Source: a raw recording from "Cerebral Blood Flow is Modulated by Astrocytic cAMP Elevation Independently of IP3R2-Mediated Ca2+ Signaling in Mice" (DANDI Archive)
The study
The authors ask whether a rise in cAMP in astrocytes, the cells that wrap brain blood vessels, changes vessel diameter, and whether this needs calcium release through the IP3 receptor type 2. bPAC, a bacterial enzyme that makes cAMP under blue light, was expressed in mouse cortical astrocytes by AAV. Control mice, IP3R2 knockouts, startle and whisker stimulation serve as comparisons.

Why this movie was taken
It is one of many recordings in the collection, not chosen for what it shows. A bPAC mouse (C57BL/6j male, 10 weeks, ketamine-xylazine anaesthesia) is filmed from above over somatosensory cortex with a one-photon macroscope. A red astrocyte calcium indicator brightens as calcium rises; vessels are dark and single cells are not resolved. Left: fluorescence, fixed contrast. Right: smoothed change from the first 14 s (mid-grey none, white brighter, black dimmer; ±26.9%). A 25 ms blue pulse is expected at about 14 s, but its time is not stored in the file. Clip 0 to 89.4 s, 150 frames, about 0.6 s apart, each averaging 3 raw frames; an excerpt of a longer recording. Blood volume, movement and bleaching also alter brightness; motion and bleaching are uncorrected. Scale not recorded.

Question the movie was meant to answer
Does astrocyte calcium-indicator fluorescence change after the blue-light pulse and, if so, when, where and in which direction?

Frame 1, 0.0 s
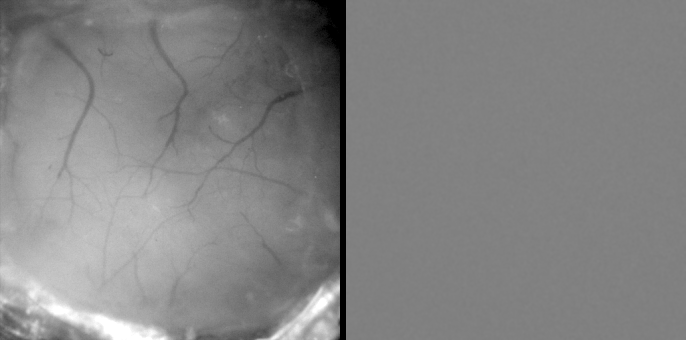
Astrocytes tile this patch of somatosensory cortex and wrap its vessels with endfeet, so they sit between neurons and the smooth muscle and pericytes that set vessel diameter. In other work, their large calcium rises mostly follow Gq-coupled receptors, noradrenergic ones especially, which generate IP3 and open IP3R2 channels on the endoplasmic reticulum. Here bPAC offers a different entry point: blue light makes it convert ATP to cAMP inside the astrocytes. cAMP could act through PKA or Epac, and the experiment asks whether calcium follows and whether the vessels respond.

The astrocytes are now at rest, before the expected pulse. Their pooled indicator fluorescence forms a diffuse glow in which pial vessels and their fine branches stand out dark, because blood carries no indicator and haemoglobin absorbs light. The uneven glow probably reflects differences in expression, illumination and overlying tissue more than differences in calcium. The change map is flat across the cortex, so no region departs from its baseline average, although this frame is itself part of that baseline. Ketamine-xylazine probably helps keep the cells quiet, since xylazine suppresses noradrenaline release. Any later brightening must also be weighed against blood volume, because a dilating vessel absorbs more light and dims the signal.

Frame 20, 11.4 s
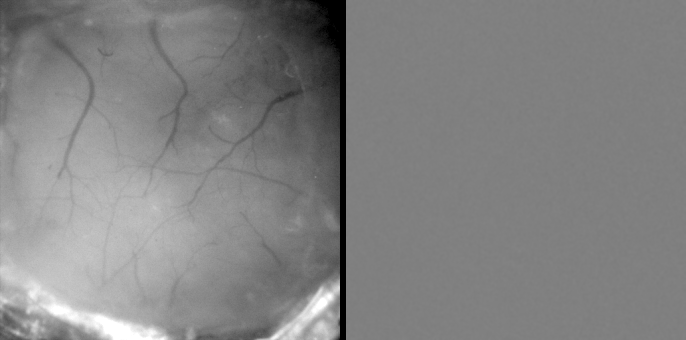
The astrocyte population stays at rest through these 11 seconds: the change map shows no wave or patch of indicator fluorescence over parenchyma or vessels, and the pial vessels keep the same course and width. Bulk astrocyte calcium, averaged over many cells, is therefore steady, and changes in blood volume are too small to see.

This quiet does not mean that each cell is silent. In other work, astrocytes make small, brief calcium events in their fine processes even under anaesthesia, but these are unsynchronised and would average out here, where single cells are not resolved. What is missing is a coordinated, tissue-wide rise of the kind that noradrenaline release drives in aroused mice.

The whole field does lose a little light, about 0.03% per second with flicker of similar size, which is probably bleaching. That is too small to imitate an abrupt response after the expected pulse, but over a minute it could add up to a percent or two, so a slow late dimming would have to be judged against it.

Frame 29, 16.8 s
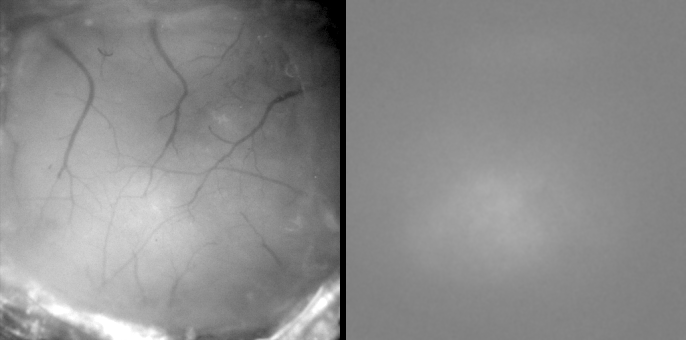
Astrocyte calcium now rises across a broad patch of cortex. The change map stays essentially flat until 15.6 s. At 16.2 s indicator fluorescence is already up by about 4% where the fine pial branches converge and by about 1% in the cortex around them, and by 16.8 s these reach about 9% and 2-4%. A distant band of cortex rises too, so far barely more than its surroundings.

The rise starts about 2 s after the expected pulse. That lag fits a signalling chain better than stray blue light or direct photoswitching of the indicator, which should appear at once, although the true pulse time is unknown. Control mice filmed in the same way show no rise at this time, which also argues against an effect of light alone. Probably bPAC raises cAMP first, and many astrocytes then release stored calcium nearly together; whether IP3R2 is involved cannot be read here. The focus may mark the strongest illumination or bPAC expression. All regions start within about one frame, so no spread from cell to cell is evident.

Less blood would also brighten the tissue, but the pial vessels do not narrow, so a calcium rise is the likelier explanation.

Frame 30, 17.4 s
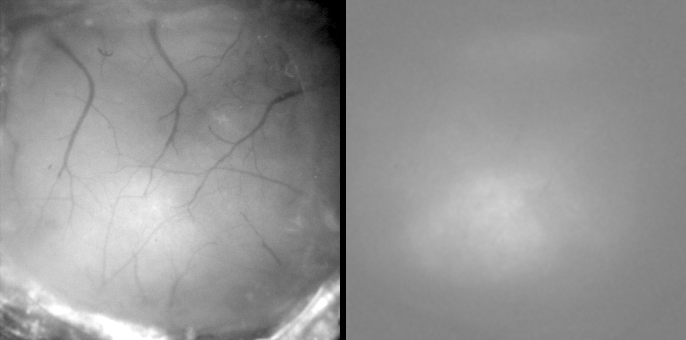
Astrocytes are still in the steep phase of the calcium rise: within one frame interval, about 0.6 s, indicator fluorescence at the focus climbs from roughly 9% to about 16% above baseline. The patch brightens mostly in place, its brightest part staying over the same converging pial branches, while the surrounding cortex and the distant band also rise by a few percent. With no front moving outward, this looks like many astrocytes responding in parallel rather than a wave passed between neighbours, although scattered light blurs the edges.

Such a fast rise is probably helped by positive feedback, since in other work cytosolic calcium sensitises IP3 receptors and promotes further release from the endoplasmic reticulum. One possible entry point for cAMP is known from other cells, where PKA phosphorylation potentiates calcium release through IP3R1 and IP3R2 [PMC5471599], but that step is not shown here. The focus lies among the brighter tissue at rest, so stronger expression or less diluting background may exaggerate its lead. Pial vessels keep their width, so narrowing does not explain the brightening.

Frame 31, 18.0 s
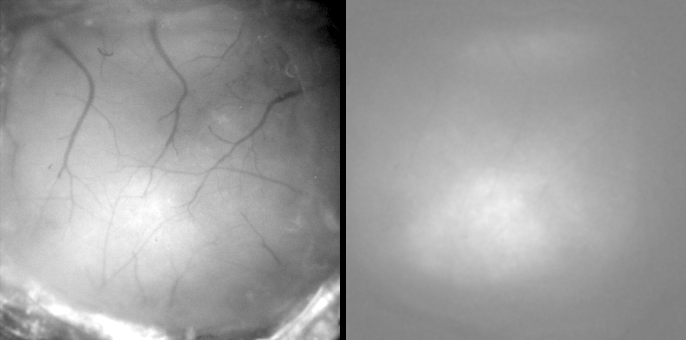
Astrocyte calcium keeps climbing and the response now takes in much more of the cortex. Indicator fluorescence at the focus goes from about 16% to 22% above baseline in 0.6 s, with little sign of slowing, so release into the cytosol still outpaces the pumps that clear calcium. The brightest tissue stays over the same converging pial branches.

The surrounding cortex rises proportionally faster, for example from about 8% to 12% nearest the focus. Light scattered from the focus should stay a fixed fraction of it, so these astrocytes are probably raising their own calcium, a little more slowly. Weaker stimulation could slow them, because less bPAC or light would reach a release threshold later; ATP or IP3 passing between cells could add to this. The distant band is now up by about 7%, but the cortex between is up by about 6%, so the band is a shallow crest on a continuous response rather than a separate one. With every region already rising within about a frame of the focus, a wave travelling out from it is still unlikely.

Pial vessels show no change in width, so a vascular response is not yet evident.

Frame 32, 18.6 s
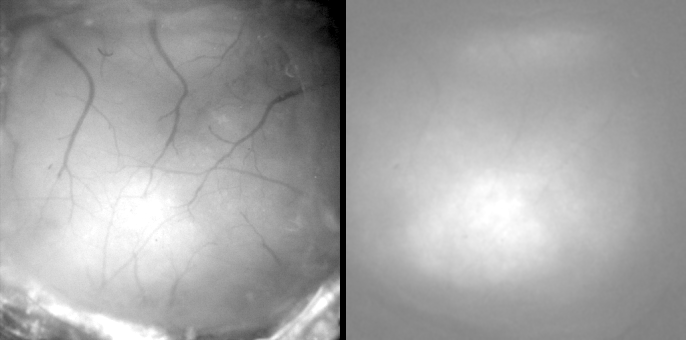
Astrocyte calcium is still rising, with no plateau yet: indicator fluorescence at the focus goes from about 22% to over 26% above baseline, and a small area already reaches the top of the map's scale, so further growth there is partly hidden. About 2.5 s after the first clear rise, release and any entry still outpace clearance by SERCA and plasma-membrane pumps, although indicator kinetics may stretch the apparent rise. The surrounding astrocytes gain another 2-3%, and the brightest tissue stays in place, which again favours parallel recruitment over a travelling wave.

The large pial vessels stand out as thin, darker lines in the change map, because they brighten less than the adjacent tissue. The lines have deepened along with the calcium signal since about 17.4 s, with the oblique vessel strongest. The lumen holds no indicator, so it should lag its neighbours in just this way. Dilation would also darken the vessels, but their widths hold within a few percent and the tissue does not shift enough to matter, so a vascular response remains only a possibility.

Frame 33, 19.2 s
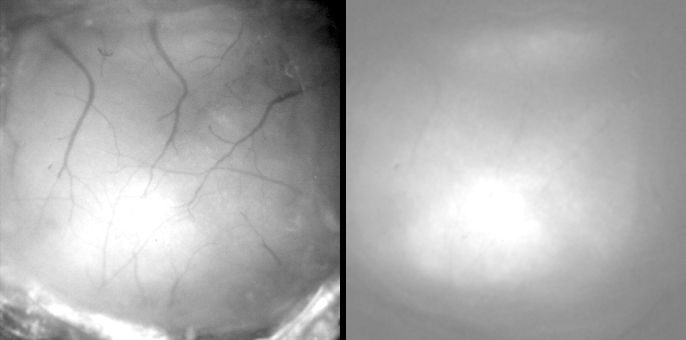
Astrocyte calcium rises further, and the response is still recruiting tissue. Indicator fluorescence at the focus now exceeds the map's limit of about 27% over a compact area, so whether release there is slowing can no longer be read. The surrounding astrocytes are more informative: they gain about 2% in this 0.6 s, and the distant band a similar amount, so calcium release and any entry still outpace clearance, though these gains are a little smaller than in the previous step. The growing saturated area is not a travelling front, because a rise in place pushes more tissue past the same limit.

The darker lines along the three large pial vessels deepen in step with the tissue beside them, the oblique one most. Each vessel trails its neighbouring astrocytes by a nearly fixed share, about 5% of the tissue rise for the leftmost vessel and 15% for the oblique one. A lumen without indicator would give that pattern. Dilation developing after the calcium rise should instead make the share grow. The vessels themselves do not widen, so dilation remains unproven.

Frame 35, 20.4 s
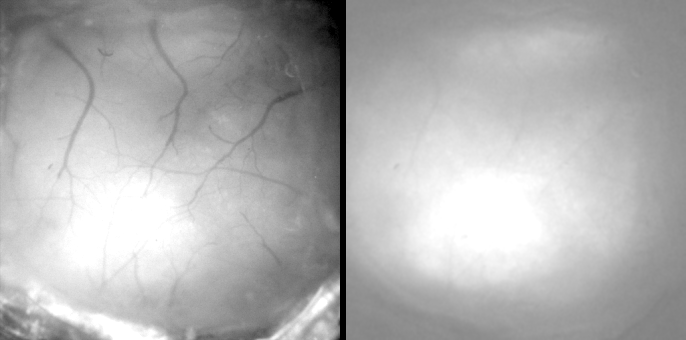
Astrocyte calcium is still rising over these 1.2 s, but the edge of the strongest response moves unevenly. Tissue above the map's 27% limit roughly doubles in area, mostly on the side toward the leftmost large vessel, where the astrocytes beyond it also gain about 4%. On the opposite side the edge hardly moves, yet the cortex there and the distant band still gain 2-3%, similar in proportion to their own smaller signals. Release therefore still exceeds clearance throughout, though each step is getting smaller.

Astrocytes on the expanding flank are probably catching up after a weaker or slower start. Uneven bPAC expression or light could explain that, as could ATP or IP3 passing between neighbours; with the centre saturated, a moving edge cannot separate these.

The dark lines along all three large vessels persist, and the oblique vessel's is the deepest. They still track the neighbouring tissue in nearly fixed proportion and no vessel widens, so an indicator-free lumen explains them without dilation.

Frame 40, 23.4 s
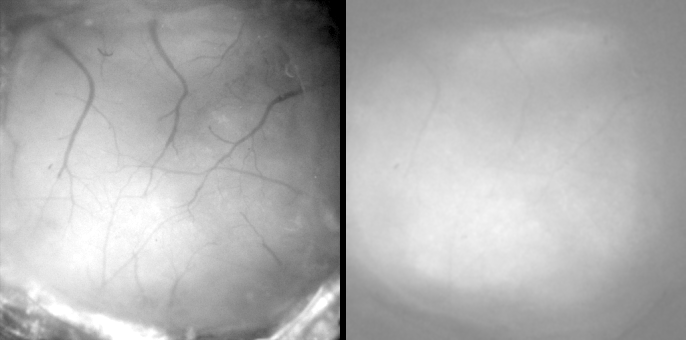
Astrocyte calcium has passed its peak and is falling at the focus. The area above the map's limit holds until about 21.0 s, shrinks by 21.6 s, and is gone by 22.8 s, leaving the focus about 23% above baseline at 23.4 s. The flanks peak at about 21.0-21.6 s and lose only 1-2% afterwards, so the response becomes flatter and broader: the tissue that rose most falls fastest, with every region turning over within about a second.

SERCA and plasma-membrane pumps probably now outpace release, perhaps because high calcium inactivates IP3 receptors or stores are partly drained. In neurons, a cAMP-gated current evoked by a brief bPAC pulse takes about 10 s to fall by half from its peak [PMC8522238], so cAMP here need not have fallen far yet.

Increased blood volume could add to the dimming, but the large pial vessels give little sign of it. Their dark lines were deepest around 20-22 s, when the tissue was brightest; the oblique and middle ones now soften as the signal falls, while the leftmost holds. Vessel widths are unchanged.

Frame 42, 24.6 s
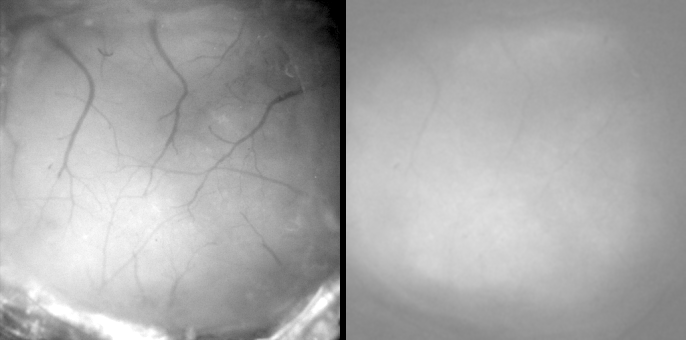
Astrocyte calcium is now falling across the whole responding cortex, not just at the focus. Over 1.2 s, indicator fluorescence at the focus drops steadily from about 23% to 19% above baseline, and the flanks and the distant band lose 2-3% each. Relative to their own size the losses are similar, and no trailing front keeps rising as the centre falls. The decline, about 3.5% per second, is roughly a third of the steepest rise, as expected if pumps return calcium gradually to the endoplasmic reticulum and out of the cell after fast release; slow unbinding from the indicator could stretch it further.

Bleaching is a poor explanation for so abrupt a reversal after a nearly flat baseline. A tissue-wide increase in blood volume could contribute, since it would dim all regions together. The vessel lines weaken slightly along with the tissue signal, the oblique one still the strongest, and no large pial vessel widens, so dilation is unproven.

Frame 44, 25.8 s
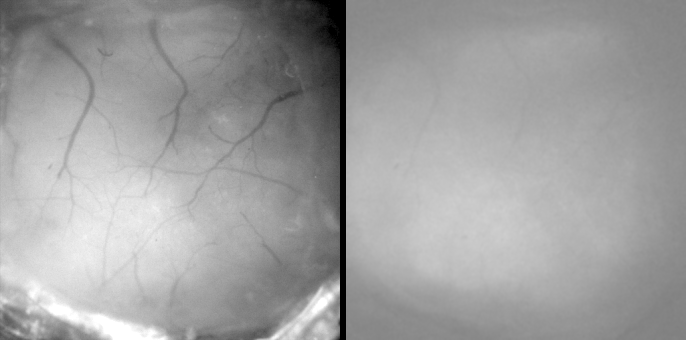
Astrocyte calcium keeps falling across the whole responding cortex, with no sign of a second rise. Over 1.2 s, indicator fluorescence at the focus slips from about 19% to about 15% above baseline, and the flanks and distant band each lose 2-3%, in two similar steps. The focus remains the highest point, so the response is shrinking in place rather than moving elsewhere. Clearance probably still exceeds release and any entry everywhere, with no region held up by prolonged release.

Because all regions fall together, a shared drop from rising blood volume could still be adding to local calcium clearance. The large vessels offer little support for this: their lines soften along with the calcium signal, the oblique one remaining the clearest, and keep close to the same proportion of it. That suits a lumen without indicator beside brighter astrocytes. Vessel widths are unchanged, though very small diameter changes would be missed.

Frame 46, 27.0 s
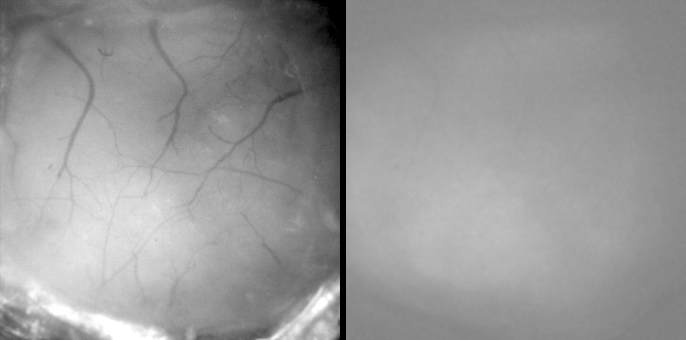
Astrocyte calcium keeps falling toward rest across the responding cortex. Over 1.2 s, indicator fluorescence at the focus drops from about 15% to 12% above baseline, less than half its peak. The flanks lose 2-3%, and the distant band sinks until it barely stands out from the cortex around it. The focus stays highest, and no region rises again.

The fall at the focus is already easing, from a little over 4% per 1.2 s at 23.4-24.6 s to about 3% now. Pumps working on a shrinking excess of calcium should slow in this way, so no renewed or prolonged release is needed to explain it. A growing blood volume could still add to the dimming, and this recording cannot separate the two.

The darker lines along the large pial vessels are weaker but still present, fading in step with the calcium signal. This adds to the case for an indicator-free lumen beside brighter astrocytes rather than sustained dilation, and vessel widths remain unchanged.

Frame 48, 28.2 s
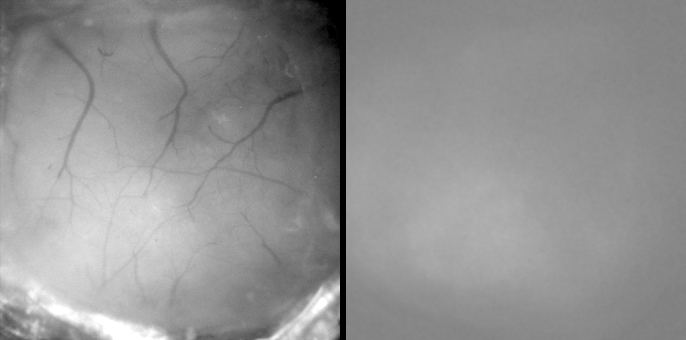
Astrocyte calcium is still returning toward rest, and the decline at the focus continues to ease. Indicator fluorescence there drops from about 12% to roughly 9% above baseline over 1.2 s, a slightly smaller loss than in the previous interval. That is what clearance by SERCA and plasma-membrane pumps should produce as the excess shrinks. The surrounding cortex loses 2-3% too and remains a few percent above baseline. The focus keeps its place over the converging pial branches, so the response ends as it began, in place.

The thin dark lines along the large pial vessels are now too faint to follow easily, with only a trace left along the oblique one. A vessel that stayed dilated should keep absorbing extra light as the astrocytes quieten, so their fading argues against sustained widening of these vessels, as does their unchanged width. Small or deeper dilations, or a diffuse rise in blood volume, could still go unseen and add to the dimming.

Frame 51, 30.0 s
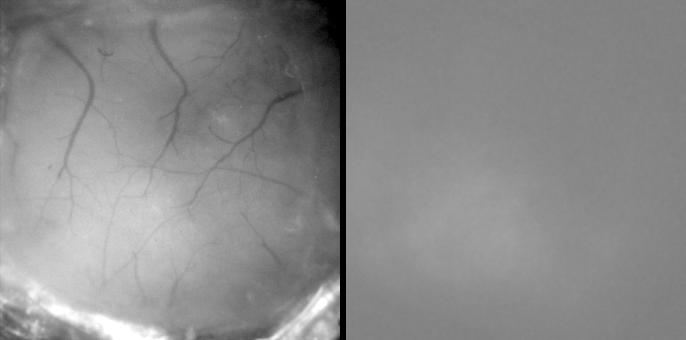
Astrocyte calcium keeps settling toward rest, with smaller losses in each step. Indicator fluorescence at the focus slips from roughly 9% to about 6% above baseline over 1.8 s, while the more distant cortex is within a few percent of baseline. The easing is weaker than simple clearance back to the pre-pulse level would give: successive 1.8 s steps since 24.6 s have removed about 29%, 31% and now 38% of the remaining excess. The signal therefore seems to be heading for a level below its starting point, or a second dimming is being added to clearance by SERCA and plasma-membrane pumps. The decay alone cannot show whether release has stopped.

No region rises again. If bPAC is still making cAMP, as is possible 16 s after a brief pulse from its slow decay in other work, sustained cAMP is not holding bulk calcium up; the release step may adapt or become refractory. cAMP itself is not measured here.

The vessel lines are nearly gone and pial widths are unchanged, although a diffuse rise in blood volume or slow bleaching could contribute to the extra dimming.

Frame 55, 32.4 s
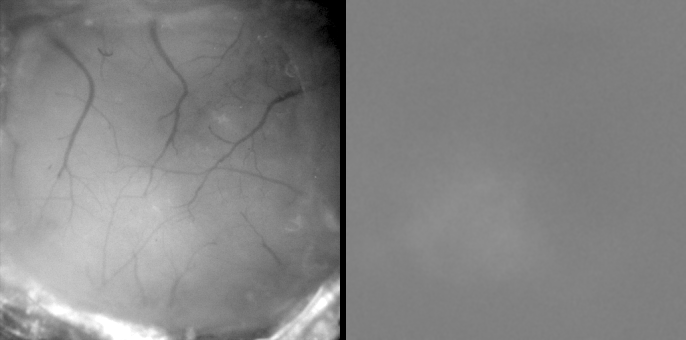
Astrocyte calcium is nearly back to rest. Indicator fluorescence at the focus falls from about 6% to 2-3% above baseline over 2.4 s, losing more than half of its remaining excess, a faster fractional fall than before. Much of the surrounding cortex is back near its pre-pulse level, but the distant band and the cortex around the oblique vessel have already passed it and sit up to about 1% below. Something beyond simple clearance by SERCA and plasma-membrane pumps is therefore lowering the light, and it appears first where the calcium response was weaker.

The residue is now a low, almost flat patch over the same converging pial branches, its margins about as high as its middle. The astrocytes that rose first and most have therefore lost most of their lead, though differences this small are close to the noise.

Pial widths are unchanged and no dark vessel lines remain. Calcium below its resting average, bleaching or a small rise in blood volume could each cause the early dimming, so reaching baseline brightness would not prove full calcium recovery.

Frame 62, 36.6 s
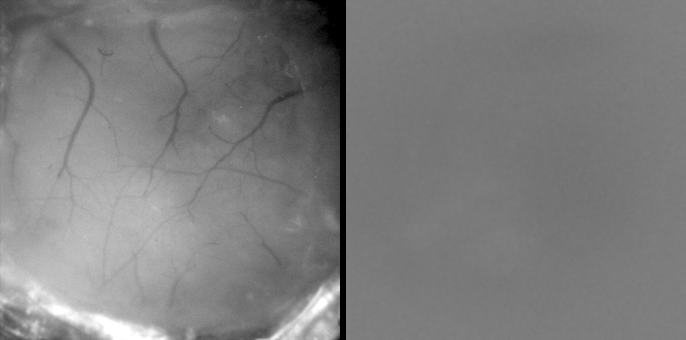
Astrocyte fluorescence now falls below its pre-pulse level almost everywhere. Over the converging pial branches it goes from 2-3% above baseline, through zero at about 35 s, to roughly 1% below at 36.6 s. The cortex beyond the oblique vessel and the distant band lead this dimming and sink to about 2-2.5% below. The old focus still stands slightly above its surroundings, so a little extra calcium probably remains there beneath a shared loss of light.

This undershoot could mean that calcium has dropped below its resting average, for instance if partly drained stores suppress spontaneous events. A diffuse rise in small-vessel blood volume would also dim the tissue, whether driven by the astrocytes or not. Bleaching probably contributes, but control mice without a calcium response lose only about 1% over the same time, more gradually.

The large pial vessels now appear very faintly lighter than the tissue around them in the change map: they lose less light, just as they gained less during the rise. Their widths are unchanged, so dilation is not established. The spreading dimming also made the late calcium decay look faster than it was.

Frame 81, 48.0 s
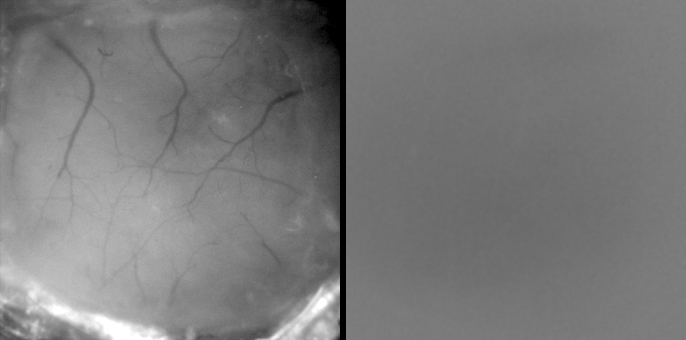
Astrocyte fluorescence at the old focus sinks from about 1% below its pre-pulse level at 36.6 s to about 3.5% below by 41 s and 4% by 44.4 s, then levels off near 4.4% by 48.0 s. The deepest dimming, which lay beyond the oblique vessel, now covers the tissue around the lower converging pial branches and overlaps the strongest calcium response. Residual calcium probably masked a dimming already present there.

The undershoot now maps closely onto the earlier response: each region is dimmed by roughly a seventh of its peak rise, plus a shared loss of a little under 1%. This links it to the indicator or to the response itself. Partly drained stores or continuing extrusion could hold bulk calcium below its resting average, and indicator lost where it was abundant could leave the same map. Astrocyte-driven dilation of small vessels could also follow it. Bleaching from steady illumination alone is insufficient, because control mice lose only 1-1.5% by this time and do so gradually. The large pial vessels stay faintly lighter than the tissue and keep their widths, so they show no dilation.

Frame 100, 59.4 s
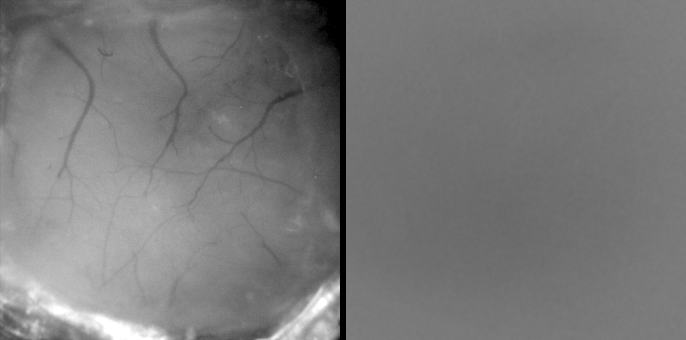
Astrocytes hold steady below their pre-pulse fluorescence. For these 11 s the tissue around the lower converging pial branches stays 4-4.5% under baseline, with no clear recovery or deepening beyond frame-to-frame flicker, and no region brightens again. The calcium response therefore remains a single transient, without oscillation or a second release, about 45 s after the expected pulse. In neurons, a cAMP-gated current evoked by a brief bPAC pulse falls by half in about 10 s [PMC8522238], so most of the drive has probably ended, though cAMP could last longer in astrocytes.

The plateau narrows the explanations slightly. Steadily accumulating bleaching should keep dimming the tissue, as it does in control mice, unless a slow recovery offsets it. A balanced state fits better: store refilling or altered membrane fluxes could hold bulk calcium a little low, or small vessels could hold extra blood. The large pial vessels keep their widths and remain very faintly lighter than the dimmed tissue, the reverse of their lines during the rise, so sustained dilation of these vessels remains unsupported.

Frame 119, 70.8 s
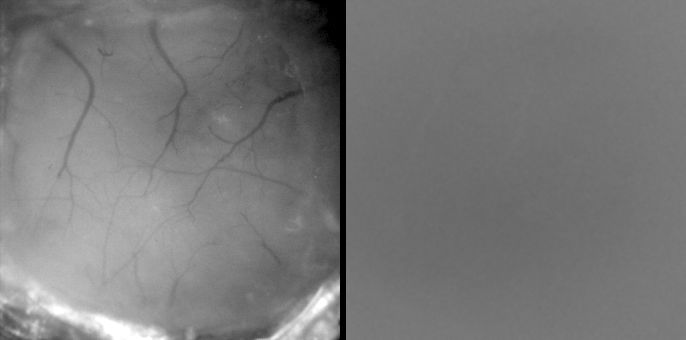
Astrocytes remain below their pre-pulse fluorescence, with no second calcium release. The tissue around the lower converging pial branches stays about 4% under baseline, and the small differences between frames are no larger than flicker. About 57 s after the expected pulse, the undershoot has already outlasted the calcium rise itself. It therefore looks like a slowly reversing state rather than the tail of clearance, such as altered calcium handling, extra blood in small vessels or lost indicator signal. Its steadiness still argues against continuing bleaching alone, but bleaching during the bright phase or a balancing drift could leave a similar offset.

The large pial vessels remain very faintly lighter than the dimmed tissue in the change map, by a few tenths of a percent, as they have since the undershoot began. This is the mirror image of the dark lines during the rise, and similar in proportion to the tissue change, so it suits lumens without indicator that follow the tissue only partly. Vessel widths are unchanged and the tissue has hardly shifted, so neither narrowing nor sustained large-vessel dilation has support.

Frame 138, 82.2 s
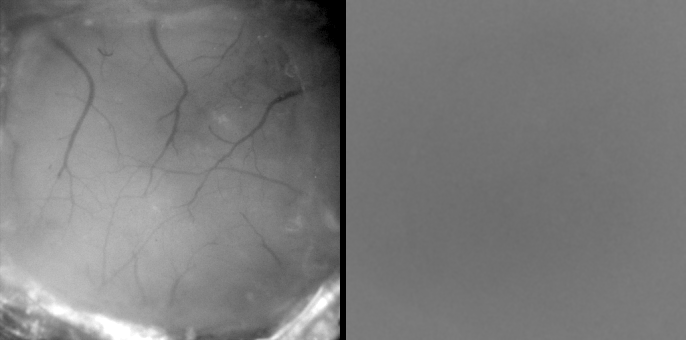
Astrocytes remain in the same low state, with fluorescence around the lower converging pial branches about 4% below its pre-pulse level and no second calcium release. Averaged over several seconds, the focus has eased from about 4.5% below near 50 s to about 4% now, while the margin of the window keeps drifting slowly down. Any recovery is thus small and very slow, about 68 s after the expected pulse. A partial return would argue against indicator lost to bleaching as the whole cause and favour lasting changes in calcium handling or in small-vessel blood volume, but the gain is too small to decide.

The faintly lighter lines along the large pial vessels persist. They are therefore not noise, and with vessel widths unchanged they still fit lumens that share only part of the tissue dimming. Any cAMP still present in the astrocytes is producing neither renewed bulk calcium release nor a visible change in these large vessels.

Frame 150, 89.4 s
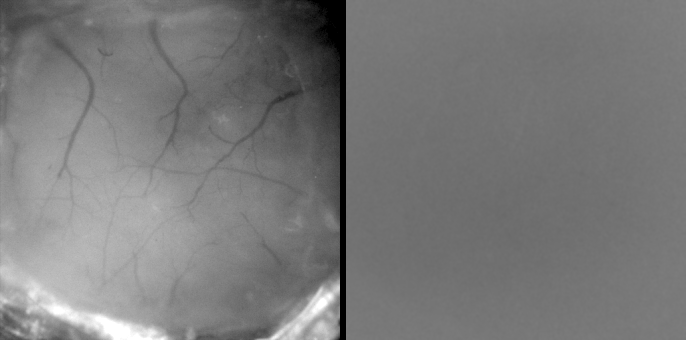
Astrocytes stay in the same low state to the end of the clip, about 75 s after the expected pulse. Fluorescence around the lower converging pial branches remains about 4% below its pre-pulse level, at most half a percent above its lowest point. No second calcium release appears, and the pial vessels keep their widths.

The astrocytes therefore gave one transient. Fluorescence began to rise about 2 s after the expected pulse, was strongest over the converging branches, peaked around 20-21 s and passed back through baseline at about 31-35 s, last at the focus. bPAC-made cAMP probably triggered this calcium release: two control mice filmed in the same way show no rise, which argues against an effect of light alone. The clip itself does not show the trigger, and no IP3R2 knockout was compared, so the channel is unknown. Part of the undershoot is probably bleaching, since the controls also dim by 2-3% by this time. The rest, which set in quickly and follows the map of the response, could be slightly lower calcium, indicator lost during the response or extra small-vessel blood.

